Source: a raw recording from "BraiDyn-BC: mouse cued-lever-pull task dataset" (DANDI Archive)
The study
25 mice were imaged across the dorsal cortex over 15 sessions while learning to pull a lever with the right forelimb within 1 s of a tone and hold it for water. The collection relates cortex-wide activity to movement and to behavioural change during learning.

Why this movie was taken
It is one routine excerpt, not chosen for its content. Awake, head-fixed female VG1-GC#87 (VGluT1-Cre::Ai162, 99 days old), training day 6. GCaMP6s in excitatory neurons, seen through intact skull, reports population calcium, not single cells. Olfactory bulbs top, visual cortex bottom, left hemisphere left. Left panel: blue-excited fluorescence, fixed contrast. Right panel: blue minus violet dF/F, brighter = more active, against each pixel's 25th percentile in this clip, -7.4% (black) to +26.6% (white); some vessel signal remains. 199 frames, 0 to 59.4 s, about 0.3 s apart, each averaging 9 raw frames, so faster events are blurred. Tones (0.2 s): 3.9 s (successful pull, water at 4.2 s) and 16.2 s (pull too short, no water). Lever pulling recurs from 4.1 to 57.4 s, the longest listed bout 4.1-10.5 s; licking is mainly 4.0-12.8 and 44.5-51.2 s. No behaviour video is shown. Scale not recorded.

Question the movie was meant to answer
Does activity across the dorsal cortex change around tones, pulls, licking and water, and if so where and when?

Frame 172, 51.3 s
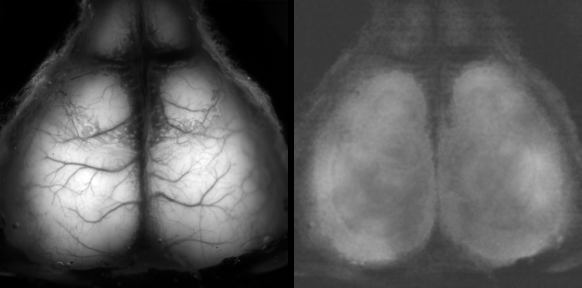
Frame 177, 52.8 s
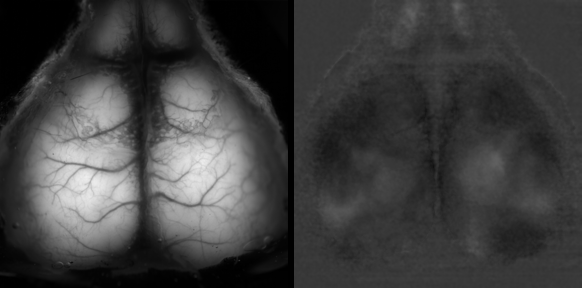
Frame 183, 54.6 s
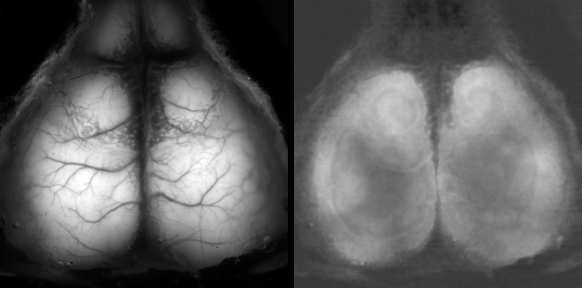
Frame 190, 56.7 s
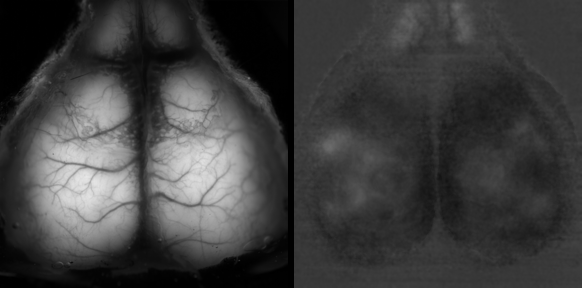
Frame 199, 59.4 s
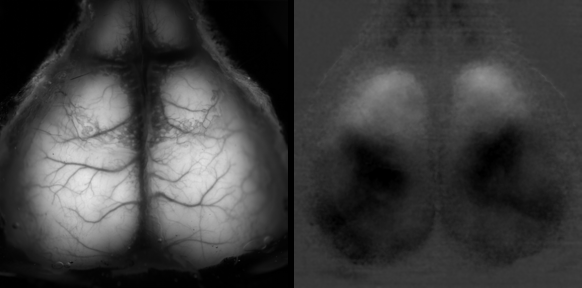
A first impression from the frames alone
Limb cortex goes dark in nearly the same footprint it used when active, while frontal cortex rises before action. Frames: the paired limb/trunk patches with anterolateral arms are bright at 57.6 s. By 59.4 s a very similar footprint is far below baseline, with a fairly sharp border against raised frontal cortex. The same layout occurs at 28.8 s and 54.3 s, each about 0.3-1 s before a listed pull, with low body movement noted. Known: sensory gating around movement is described in other work, and blood inflow follows activity by 1-2 s and absorbs fluorescence. Inference: either limb cortex is actively quieted during preparation, or the dip is the delayed blood echo of its own activation. The matching footprint suits both, and the 1-2 s delay makes the blood reading a serious rival.

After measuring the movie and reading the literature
Mostly still mouse: limb cortex dark, frontal bright
When a mouse pauses between movements, the brain area that senses its limbs usually falls to a low level, sometimes while the front of the cortex is bright; in this recording a lever pull always followed, but in the other recordings it usually did not.

First, what could not be tested: there is no data after 59.4 s, no neural recording, and movement is known only as 2 s means. One test goes against my reading: in this clip a pull followed 7 of 7 testable events (3.9 expected), and even among low-movement frames limb cortex was lower before a pull (-1.4%, 25 frames) than away from pulls (2.6%, 10 frames).

The event is real. Limb/trunk patches go from +8.3% at 57.6 s to -6.0% at 59.4 s with frontal cortex at +8.0%; frames 97 and 182 share the layout. Raw blue shows the contrast, though at 54.3 s limb is below zero only after subtraction. The footprint match with the earlier activation is partial (r -0.40 to -0.65), and 'below baseline' reflects the reference: against a 2nd percentile, limb cortex at 59.4 s is at its floor (-0.4%).

A delayed blood echo is unlikely. Violet in limb cortex is raised at the dips, violet lags plus own history leave 4-6% unexplained, and larger activations are not followed by deeper dips.

Preparation fits this clip but does not generalise. In the four other awake movies 4 of 21 testable events had a pull during or within 1.5 s, about 6.5 expected; on training day 9 the same mouse, hardly pulling, had 0 of 11. Mouse #78 shows the layout in its first still seconds and during a long listed pull. This mouse pulls every few seconds, so most pauses precede a pull.

What limb cortex does follow is body movement, in 5 of 5 awake movies from 3 mice (rho 0.54-0.89; raw blue 0.44-0.90). Of 30 layout events, 21 fell in low-movement bins. The link is firm here and in mouse #78, weak on day 9, and rests on 3 events in the other two. Frontal cortex is not consistently tied to stillness: its correlation with movement is positive in two movies, near zero in two, negative in one. The inference, not shown, is that limb cortex loses movement-related drive in pauses while frontal cortex varies separately. The anaesthetised clip lacks the layout.

A pre-pull deficit survives regressing out movement, so some active suppression cannot be excluded.

The source plots pull-aligned maps from -1 s for one session but does not discuss this in the passages read. The nearest paper, PMC9671502, reports pre-pull inhibition of motor cortex, informative limb cortex and reduced movement before pulls. What is left is the limb-low, frontal-high pairing outside pulls, in three of five awake clips: modest.

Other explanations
1. Active quieting of limb cortex in preparation (about 20%).
For: 7 of 7 testable events here precede a pull; the low-movement comparison and movement residual above.
Against: only 4 of 21 events elsewhere do so, 6.5 expected. This mouse pulled about every 2.5-3 s. In low-movement frames of the other movies, limb before a pull against away from pulls is mixed: #78 -1.7 v 1.2, #52 -1.6 v -2.8, day 9 6.7 (4 frames) v 4.0; no comparison on day 2. Deeper dips were not nearer to pulls (rho -0.48, p 0.06).

2. Delayed blood echo of earlier activation (about 5%).
For: violet falls 0.6-0.9 s after limb activity (r about -0.7); violet lags explain 42% of limb variance.
Against: violet in limb cortex is raised, not lowered, at the dips (+0.5, +2.4, +2.5% at frames 97, 182, 199). Violet lags plus own past leave -6.4, -4.4, -6.2% at the dips. Preceding peak does not predict dip depth (rho 0.15, p 0.59, n 16). Caveat: violet was rebuilt from 8-bit panels, and 405 nm may carry some calcium signal.

3. Baseline or display choice: makes the sign, not the fall or regional contrast.

4. Slow intrinsic fluctuation (about 5%): movement coupling argues against; under anaesthesia limb and frontal go together (r 0.85).

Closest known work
PMC9671502 (nearest; opened). Same: head-fixed mice self-initiating lever pulls under wide-field GCaMP6; inhibition of motor cortex from about 5 s before pulls; stereotyped pre-pull dynamics in limb cortex, generally the most informative area; repetitive pulls impose oscillations; body movements decrease before pulls. Differs: no haemodynamic correction, isolated pulls, longer time scale; an opposite frontal rise was not found in the passages read. Left as new: only that limb-low with frontal-high pairing, and that it also occurs without a following pull.
PMC10120783 (opened). Same: S1 most activated relative to rest in steady walking, anterior M2 distinct at transitions. Differs: locomotion.
PMC8285666 (opened). Same: frontal activation with suppression of a sensorimotor area (tongue/jaw) that helps withhold licking, shown causally. Differs: cue-evoked, orofacial.
PMC12871110 (abstract only): cortical motifs before spontaneous forepaw movement.
PMC12307678: source (opened).

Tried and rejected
- Subtraction as cause: rejected for frames 97 and 199 (raw blue negative), true for the sign at frame 182.
- Frame averaging (9 raw frames): can blur onset order, so a frontal rise in the last 0.3-0.6 s could overlap the movement; it cannot make a multi-frame dip. Excerpting: a 60 s clip of a mouse pulling every few seconds makes 'always before a pull' likely. Percentile baseline: makes the negative sign.
- Lagged violet and own history: does not remove the dip.
- Peak amplitude predicting dip depth: no relation.
- Per-pixel SD giving the footprint: r -0.24 to 0.02.
- Saturation: 0.24% black, 0.03% white in the right panel.
- Could not be run: whether a pull follows the clip end; electrodes; 30 Hz order; movement finer than 2 s; full-session counts.
- Weaknesses: ROIs chosen on the event frames (circular there, not elsewhere); ROIs in other mice placed by image position and signal SD, not atlas; thresholds for the layout chosen by me; 3 awake mice.

